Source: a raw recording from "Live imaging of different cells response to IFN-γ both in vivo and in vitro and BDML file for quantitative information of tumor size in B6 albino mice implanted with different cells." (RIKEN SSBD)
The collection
Mouse tumour cell lines carrying a two-promoter interferon sensing probe were imaged in culture and as subcutaneous tumours in mice. The culture movies are widefield time-lapses from the untreated arm of a proliferation assay; no IFN-γ-treated cultures are included.

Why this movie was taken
It is one recording from that untreated arm. Mouse BrafV600E melanoma cells stably carrying ISP-GAS are in a glass-bottom 96-well plate, with no IFN-γ added. Two panels show the same 327 µm wide field: left, DIC; right, fluorescence. Cyan is nuclear-targeted Turquoise-GL from the constitutive PGK promoter, a reference; red is mCherry-Akaluc driven by GAS repeats; overlap looks whitish. 40x objective, one plane, 0.64 µm per pixel. There are 11 frames, nominally 2 h apart, from 0 to 20.6 h; time since plating is unknown. Single cells cannot always be followed between frames. DIC shading was removed and red lightly smoothed. Contrast is fixed per channel, with weak red stretched far more than cyan, so visible red alone does not indicate interferon stimulation. No registration, fluorescence background or bleaching correction.

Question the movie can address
Without added IFN-γ, what do the number, shape and arrangement of the cells and the two reporter signals do over about 20 h?

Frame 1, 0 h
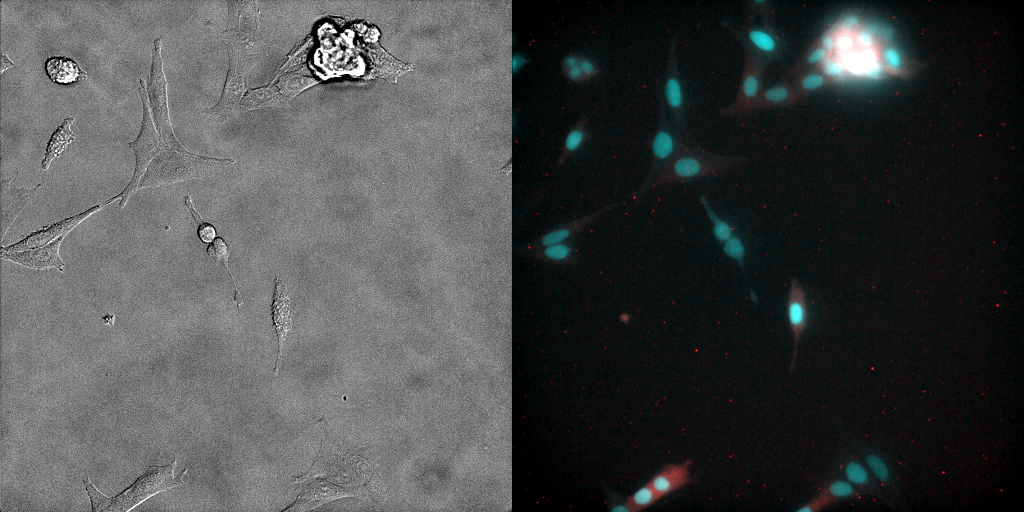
These are mouse melanoma cells whose BrafV600E kinase drives the MEK-ERK growth pathway without normal upstream control, so they should proliferate without added IFN-γ. If IFN-γ were present, its receptor would activate JAK1/2, and phosphorylated STAT1 dimers would bind the GAS repeats and switch on mCherry-Akaluc. PGK-driven Turquoise-GL instead marks nuclei regardless of interferon. This untreated culture therefore tests growth, behaviour and the probe's basal activity.

At the start the cells are sparse, with roughly twenty distinguishable nuclei outside one clump and much bare glass to grow into. Most are attached and spread as spindles or multipolar cells with long processes, some touching neighbours. Two small rounded cells abut mid-field, each with a thin process and its own nucleus; they are possibly recent daughters, though no division has been seen. A rounded cell near the upper left has Turquoise-GL split into several lumps, suggesting nuclear fragmentation or multinucleation.

GAS-driven mCherry is faint in most cytoplasm but stronger in a cell group at the lower edge, probably reflecting uneven basal promoter activity or probe copy number. The clump is piled up and perhaps includes dying cells; its thickness and out-of-focus light inflate both signals, so its brightness cannot be read as induction.

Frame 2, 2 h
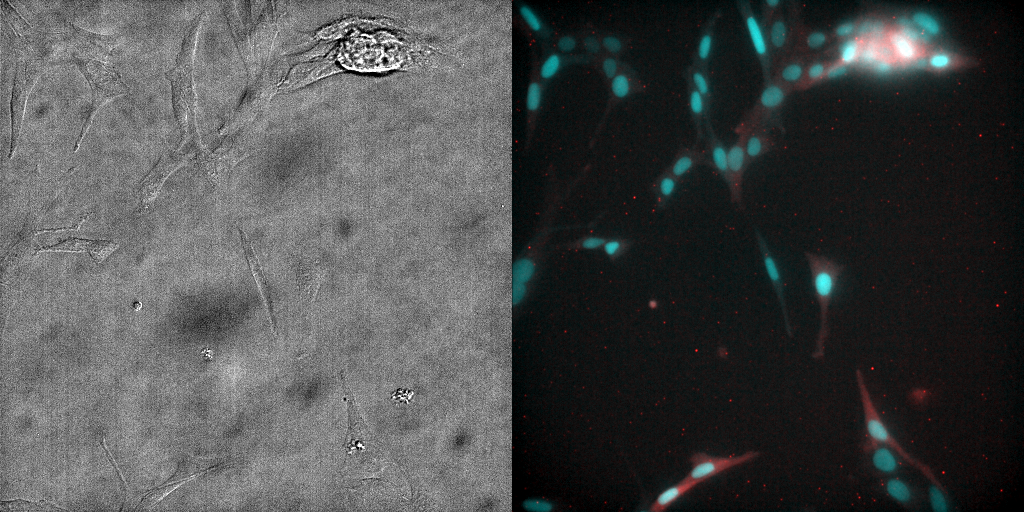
The melanoma cells are spreading and migrating without added IFN-γ. Distinguishable nuclei outside the clump rise from about twenty to nearly forty, too fast for division alone. Debris shows that the imaged field moved about 20 µm, which revealed roughly seven nuclei at the left and lower edges. Most of the others lie in the upper left and along a chain below the clump, so cells probably emerged from the clump or crawled in; the count in the open area below hardly changed. Closely paired, small nuclei fit recent mitoses, but no division was caught.

The clump is lower and less saturated, with more separate nuclei around it. Cells probably crawled out or dead material detached, so its dimming need not mean reduced promoter activity. The isolated cell with the brightest Turquoise-GL now has a broad end and a narrow tail and has moved about 11 µm toward the broad end, typical of mesenchymal migration. The rounded pair is gone. A thin spindle nearby may be one of them re-spread, but the other cannot be traced.

GAS-driven mCherry remains uneven: strong in the lower-edge pair and now in a spindle at lower right, faint elsewhere. The pair's nuclei have separated from about 14 to 28 µm, so they are probably two cells rather than one binucleate cell. This still looks like basal variation between cells rather than a culture-wide response.

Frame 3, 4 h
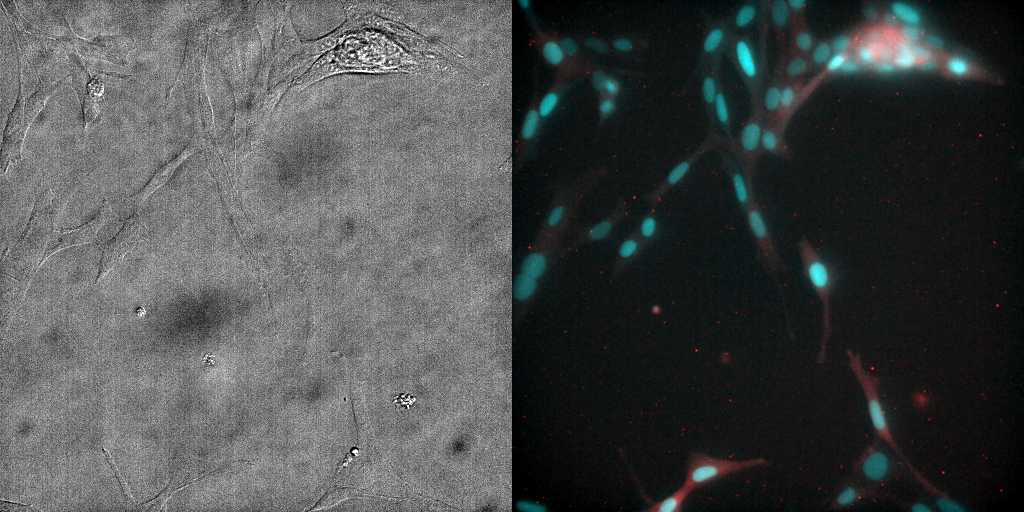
The melanoma cells are mainly spreading out this interval. Distinguishable nuclei outside the clump remain at about forty, so the earlier apparent doubling did not continue, supporting immigration and dispersal as its main cause. Below the clump, the chain of cells reaches into bare glass as branching strands. One nuclear pair, if correctly matched, travelled about 45 µm while keeping its spacing, suggesting a binucleate cell or two cells moving together. The thin spindle has left its position, probably joining a strand, while a faint process remains where its tail lay, as expected when adhesions hold the rear.

The clump has broadened, with drawn-out ends and concave edges, consistent with cells pulling outward on its adhesions. In the upper left, a rounded, granular cell now coincides with two small, bright nuclear bodies. They could be new daughters or condensed chromatin in a dying cell; this frame cannot decide.

GAS-driven mCherry keeps its uneven pattern without a general rise, as expected for basal expression.

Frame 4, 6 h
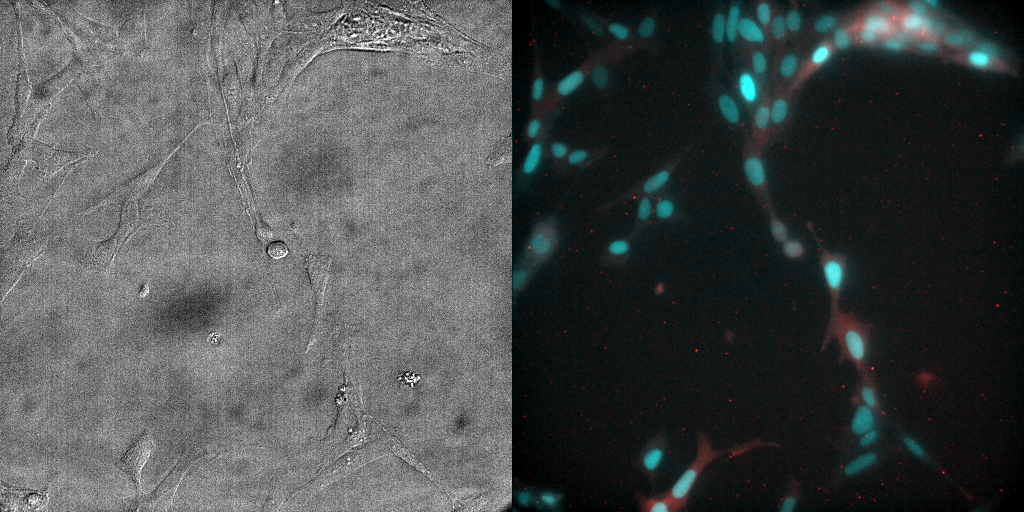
A melanoma cell has probably just divided at the tip of the chain below the clump. Where a spread cell with a sharp nucleus lay at 4 h, two pale, rounded bodies now adjoin, the outer one sharply round in DIC. Turquoise-GL is diffuse and mixed with mCherry in both, as expected when nuclear envelope breakdown releases a nuclear reporter and daughters have yet to re-import it. A dying cell remains possible. In the upper left, the granular rounded cell is gone; two smooth oval nuclei lie nearly 60 µm away over the substrate, too far to match securely as its daughters, so its fate stays open.

The lower-right spindle has crawled about 35 µm up to meet the bright-nucleus cell, and that cell has turned back, moving about 14 µm down toward it as its broad end narrowed. Their thin processes already pointed toward each other at 4 h, so they may have steered by contact or pulled each other in. The earlier front has therefore reversed.

Distinguishable nuclei outside the clump near fifty, but debris shows a field shift of about 14 µm, which revealed some cells at the lower edge. The clump has flattened further, and GAS-driven mCherry shows no general rise.

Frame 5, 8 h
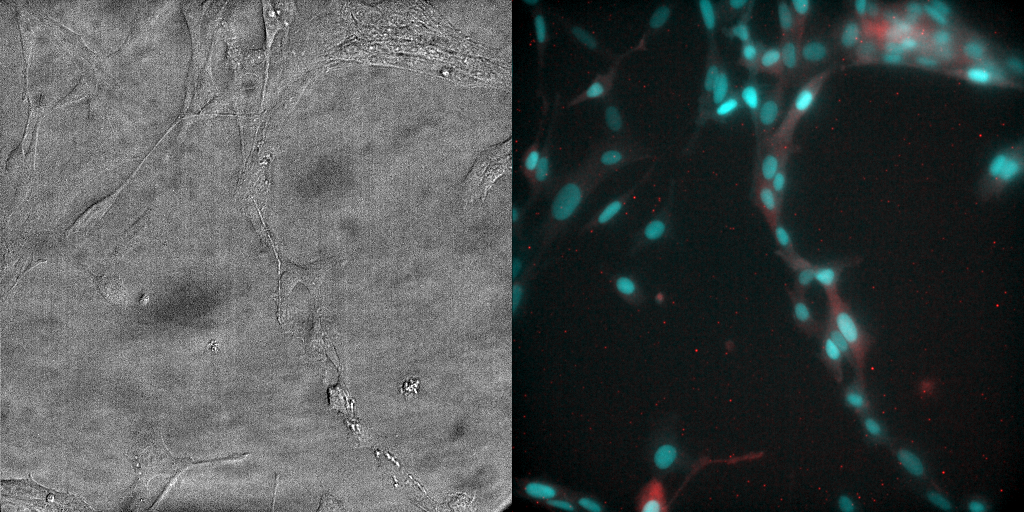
The melanoma cells have closed the gap between the clump's chain and the lower group, forming one nearly continuous strand to the lower edge. Cells probably crawled in from both sides, using neighbours as guides. The forked cluster lower down has become a nearly single file of nuclei, as if contractile cells were pulling a line taut between adhesions; refractile material along it could be thickened cell bodies or debris.

The two rounded bodies are gone. Small, smooth nuclei with sharply confined Turquoise-GL now lie near that site, and no corpse remains there, favouring division with nuclear re-import and re-spreading over death. Cell identities in the crowded junction are uncertain, however.

Distinguishable nuclei outside the clump are only slightly above fifty, including an overlapping pair entering from the right, so growth is not clearly separable from migration. GAS-driven mCherry is stronger in a compacted lower-edge cell, probably through greater thickness, without a general rise.

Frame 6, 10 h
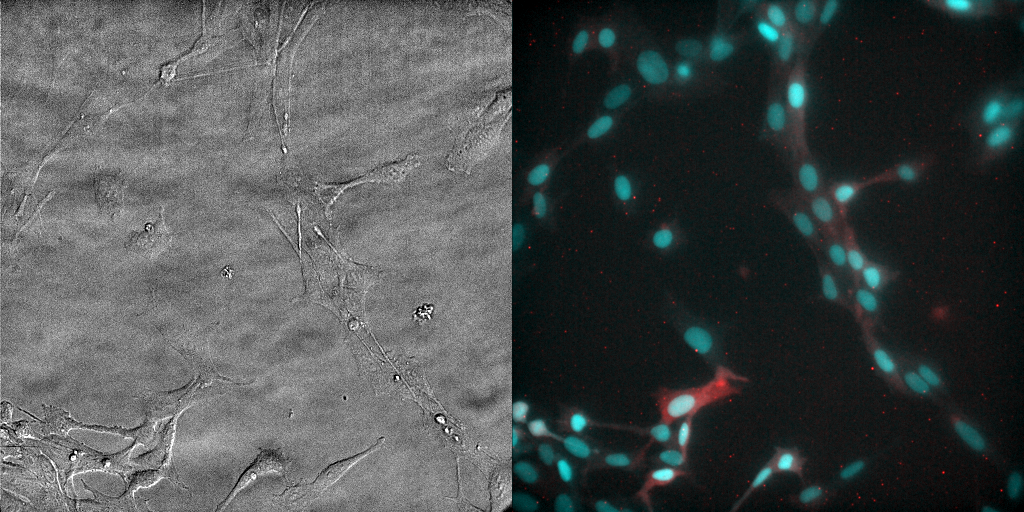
The melanoma cells are consolidating their strand and sending a new branch into bare glass. The gap inside the fork has closed as neighbours moved together, leaving nuclei two or three abreast. From the junction, where only a short process pointed outward at 8 h, a cell now extends with its nucleus about 40 µm out and a cytoplasmic link behind, probably migrating from the strand, although division could have supplied it.

Two separate debris particles and the clump's edge moved together by nearly 50 µm, so the imaged field shifted: the clump left view rather than dispersing, and the lower-left network was largely revealed. On ground visible at both times, nuclei rise only from about 38 to 44, a net gain that mixes division with migration. In the revealed network, two small round nuclei side by side, rich in both reporters, may be recent daughters.

The strongest GAS-mCherry cell is now spread yet about as bright as when compact at 8 h, so thickness alone is a weaker explanation; higher basal expression or probe copy number is likelier. Several cells just beneath it have intermediate mCherry, while most of the field stays dim. That patchiness fits cell-to-cell or clonal variation better than a shared interferon response.

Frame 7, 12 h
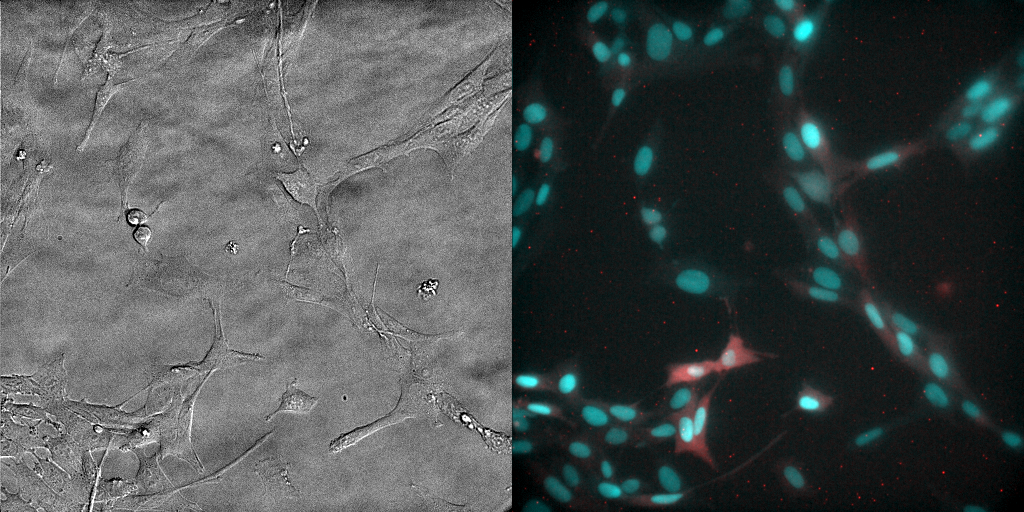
Melanoma cells are dividing without added IFN-γ. The small spread cell between the strand and the left-hand cells, which had one nucleus at 10 h, is replaced at the matching place by two abutting rounded cells with small, pale nuclei. This is the clearest division so far, with the daughters not yet re-spread. The strongest GAS-mCherry cell has probably divided too: two similarly bright bodies joined by a narrow neck, each with a smaller nucleus, now occupy its site. Inherited mCherry would keep both bright, so an additional bright cell need not mean promoter activation.

Within the strand, Turquoise-GL fills one polygonal cell without a sharp nucleus, suggesting nuclear envelope breakdown at mitotic entry. The cell is not clearly rounded, so nuclear rupture remains possible.

The new branch has reached the right-hand group, its nucleus elongated along the bridge as if under tension. Debris shows only about a 15 µm field shift, too little to explain these changes. GAS-mCherry shows no general rise.

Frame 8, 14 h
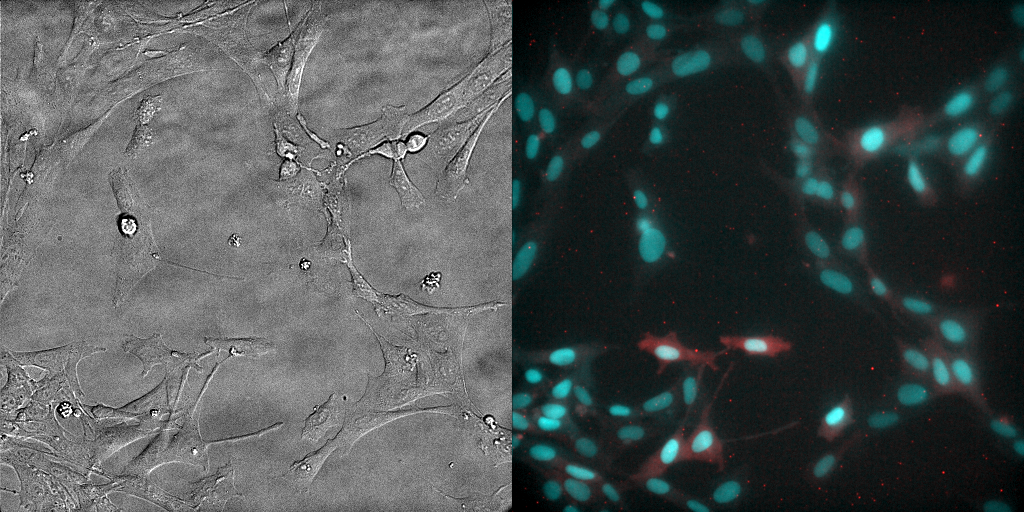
The melanoma cells are completing divisions and spreading again without added IFN-γ. The two strong GAS-mCherry daughters have crawled apart, their nuclei going from about 23 to 57 µm apart while a fine thread still nearly joins them, perhaps a stretched midbody bridge or a retraction fibre. Turquoise-GL in their nuclei is now stronger on average, and the nuclei together are larger, consistent with expansion and reporter re-import after mitosis. Both remain mCherry-rich, as inheritance predicts.

In the strand, two touching nuclei now lie close to where Turquoise-GL was diffuse, favouring mitosis over nuclear rupture, although crowding leaves identity uncertain. On the right-hand bridge, a smooth, rounded cell with no sharp nucleus of its own may be entering division.

The left-hand daughters cannot be matched securely. A granular, refractile body there, overlying a small nuclear signal, could be a dying cell or a mitotic one. Just above, two small, bright nuclei in granular, spreading cells lie about 20 µm from where a single-nucleus cell stood, so that cell may have divided too. Elsewhere, lower-strand cells have flattened into a broader sheet. GAS-mCherry still shows no general rise.

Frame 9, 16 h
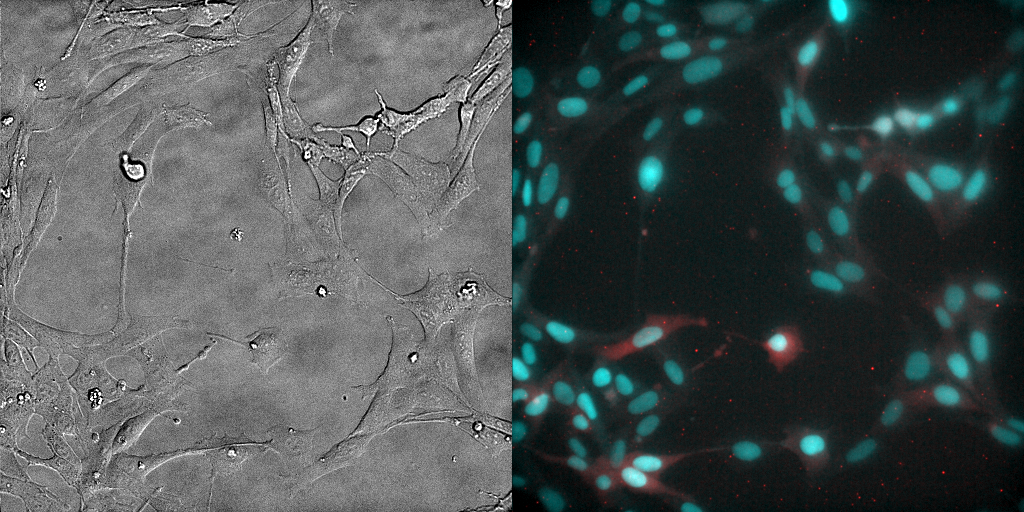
Melanoma cells keep migrating and pulling on one another, and debris shows almost no field shift this time. The strong GAS-mCherry daughters have moved from about 55 to 83 µm apart. One is now a spindle against the lower-left group, the other compact with a rounded nucleus. Beaded mCherry-positive fragments between them probably remain from a neighbour's retracted process, which reached toward that gap at 14 h.

Above, the cell bearing the refractile body has apparently crawled about 40 µm, trailing a roughly 100 µm tail, probably held by rear adhesions. The body still overlies its nucleus, which favours a corpse being carried over a mitotic cell.

On the right-hand bridge, cells have contracted into a thick, raised-looking cord. Two pale bodies with mixed Turquoise-GL and mCherry could be daughters of the rounded cell, but thickness or defocus could blur them similarly. The strand to the lower-right group has thinned to a fine process, as if pulled apart by tension. GAS-mCherry still shows no general rise.

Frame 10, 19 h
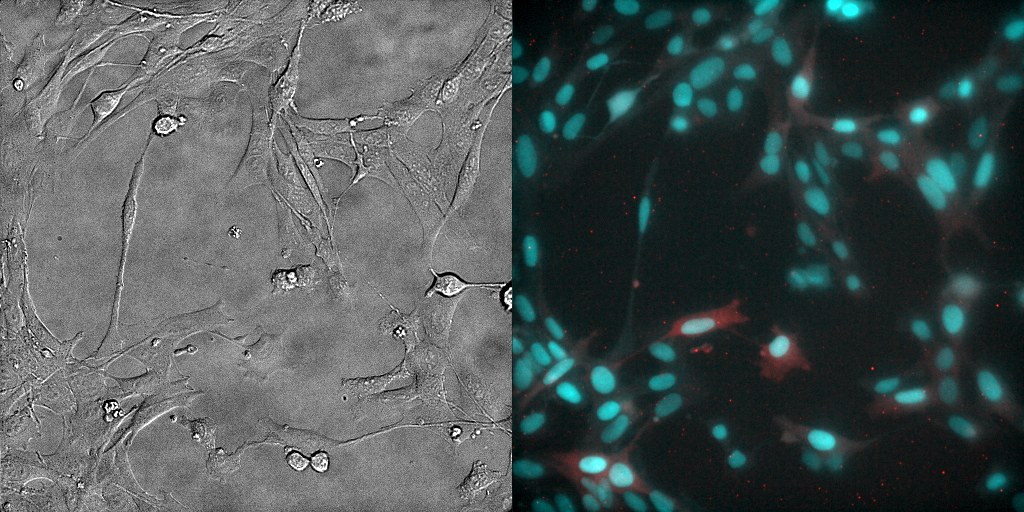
Melanoma cells are still dividing without added IFN-γ. At the bottom, two abutting round cells with small, dim nuclei are probably fresh daughters. Beside them, where one nucleus lay at 16 h, two small round nuclei about 21 µm apart in granular cells may be another pair. A smooth, narrow cell in the upper-left sheet and a rounded cell above the lower-right group have diffuse Turquoise-GL mixed with mCherry, suggesting nuclear envelope breakdown. The bridge cord has flattened into cells with distinct nuclei, supporting re-spreading after division, though less thickness would also sharpen them.

The refractile body has separated from the tailed cell and carries its own Turquoise-GL, strengthening the corpse reading and explaining the earlier overlap's brightness. The cell's nucleus moved about 27 µm down the "tail" and an mCherry particle on that process about 34 µm, so the process was probably an anchored arm able to pull the cell back. Mid-field, two neighbouring spread nuclei appear to have drawn together into a granular lump with a refractile granule like the one beside them at 16 h; these cells could be retracting or dying.

The strong GAS-mCherry daughters have come back to about 54 µm apart, reversing their separation. GAS-mCherry shows no general rise.

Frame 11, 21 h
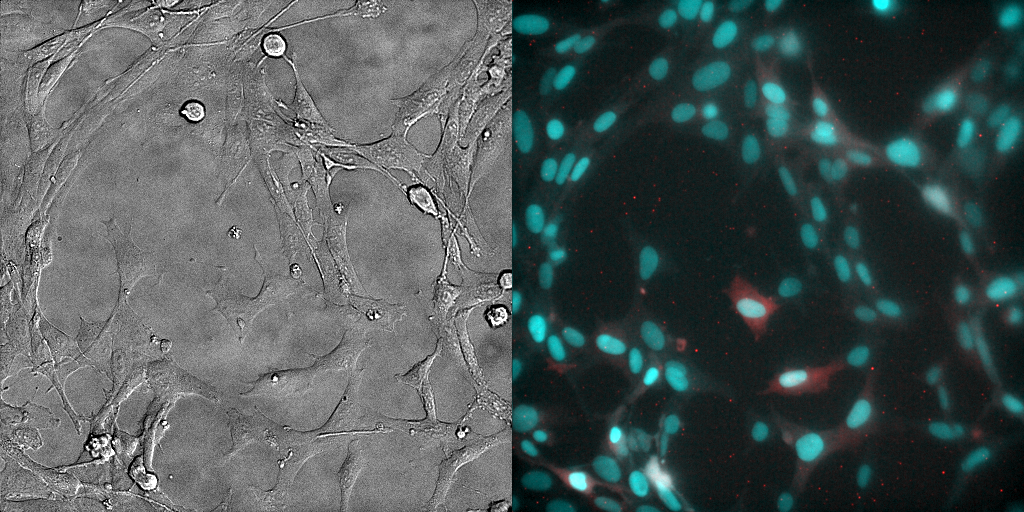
The melanoma cells remain proliferative and contractile without IFN-γ. Debris stayed fixed, so these movements are real. The tailed cell's nucleus travelled about 32 µm toward the lower-left group and widened as its upper attachment disappeared, consistent with an anchored arm pulling the cell in and then losing tension. The strong GAS-mCherry daughters reshaped and moved, but remain about 52 µm apart.

The bottom round pair is gone and spread cells occupy the area, consistent with daughters re-flattening. Two other rounded cells, at the top and on the right-hand network, now have diffuse Turquoise-GL, so they have probably entered mitosis. The mid-field lump has also vanished; two smooth nuclei with a refractile granule beside them lie nearby, which favours a transient retraction over death.

Lower-left cells have gathered into cords around new gaps, probably by mutual pulling. A granular, refractile cell there, with compact, bright Turquoise-GL, may be dying. Next to it a smooth, two-lobed rounded body holds dense, mixed Turquoise-GL and mCherry; it could be a mitotic mCherry-rich cell, though death is not excluded and its thickness inflates both signals. GAS-mCherry ends uneven, without a culture-wide rise, as expected for basal expression; this movie cannot test inducibility.

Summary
These melanoma cells carry BrafV600E, which drives MEK-ERK growth signalling without normal upstream control. PGK-driven Turquoise-GL marks their nuclei, while GAS-driven mCherry should rise when activated STAT1 binds its promoter.

At 0 h, sparse spindle and multipolar cells surrounded a piled-up clump. By 4-8 h, cells spread and linked into strands across bare glass. The field shifted by about 20, 14, 47 and 16 µm before the 2, 6, 10 and 12 h frames, so raw counts and displacements there need correction.

At 6 h, a probable division left pale paired bodies, followed at 8 h by small, sharp nuclei nearby. At 12 h, two pairs of apparent daughters appeared, including those of the strongest GAS-mCherry cell. Rounded pairs and cells with diffuse Turquoise-GL at 19-21 h suggest that mitosis continued. Cells pulled on neighbours, cords formed and flattened, and one anchored cell was drawn toward a group by 21 h. A few refractile bodies with compact Turquoise-GL were probably dying cells. By then, a network with open gaps covered much of the field.

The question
The movie answers largely, except for inducibility. Nuclei in view rose from roughly twenty outside the clump at 0 h to about a hundred at 21 h. Comparing only ground shared by successive frames, nuclei still rose about 2.5-fold from 2 to 21 h. Probable divisions (6, 12, 19 and 21 h) show proliferation contributed, but this gain also includes net migration and cells leaving the clump, so it is not a division rate. Two replicate untreated fields also gained nuclei, about three- to fourfold. Cells went from isolated spindles (0 h) through strands (6-10 h) to a sheet and cord network (16-21 h).

Turquoise-GL stayed nuclear in most cells, diffusing in probable mitoses; its typical brightness per nucleus held steady, so its total rose with nuclei in view. GAS-mCherry remained uneven: its median around nuclei, above background, stayed flat from 0 to 21 h, here and without a sustained rise in the replicates. Weak-red stretching and thick cells limit quantification. Without a treated arm, inducibility is untested.

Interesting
1. A lower-edge pair was already rich in GAS-mCherry at 0 h; a probable descendant or member was equally bright at 10 h, and its probable daughters stayed bright from 12 to 21 h. Cells beneath it were intermediate. Inherited protein, probe copy number or higher basal STAT activity could explain this. Persistence from 10 h is fairly certain, the earlier link less so, and the cause is unknown. Sort bright and dim cells, measure copy number and pSTAT1, and follow their progeny with JAK inhibition.

2. Those daughters separated to about 83 µm by 16 h, then came back to about 54 µm by 19 h. Both movements are fairly secure; a tether, contact guidance or chance is a guess. Image membrane and midbody markers every few minutes, and cut any link with a laser.

3. Some cells may contain two nuclei, such as the left-edge pair at 0 h and the mid-field pair that seemed to contract together at 19 h. Failed cytokinesis or fusion could cause this, but closely apposed cells are a strong alternative: the lower-edge pair at 0 h separated from 14 to 28 µm by 2 h. Confidence is low. Test with a membrane label, confocal sections and DNA content, then lineage imaging.

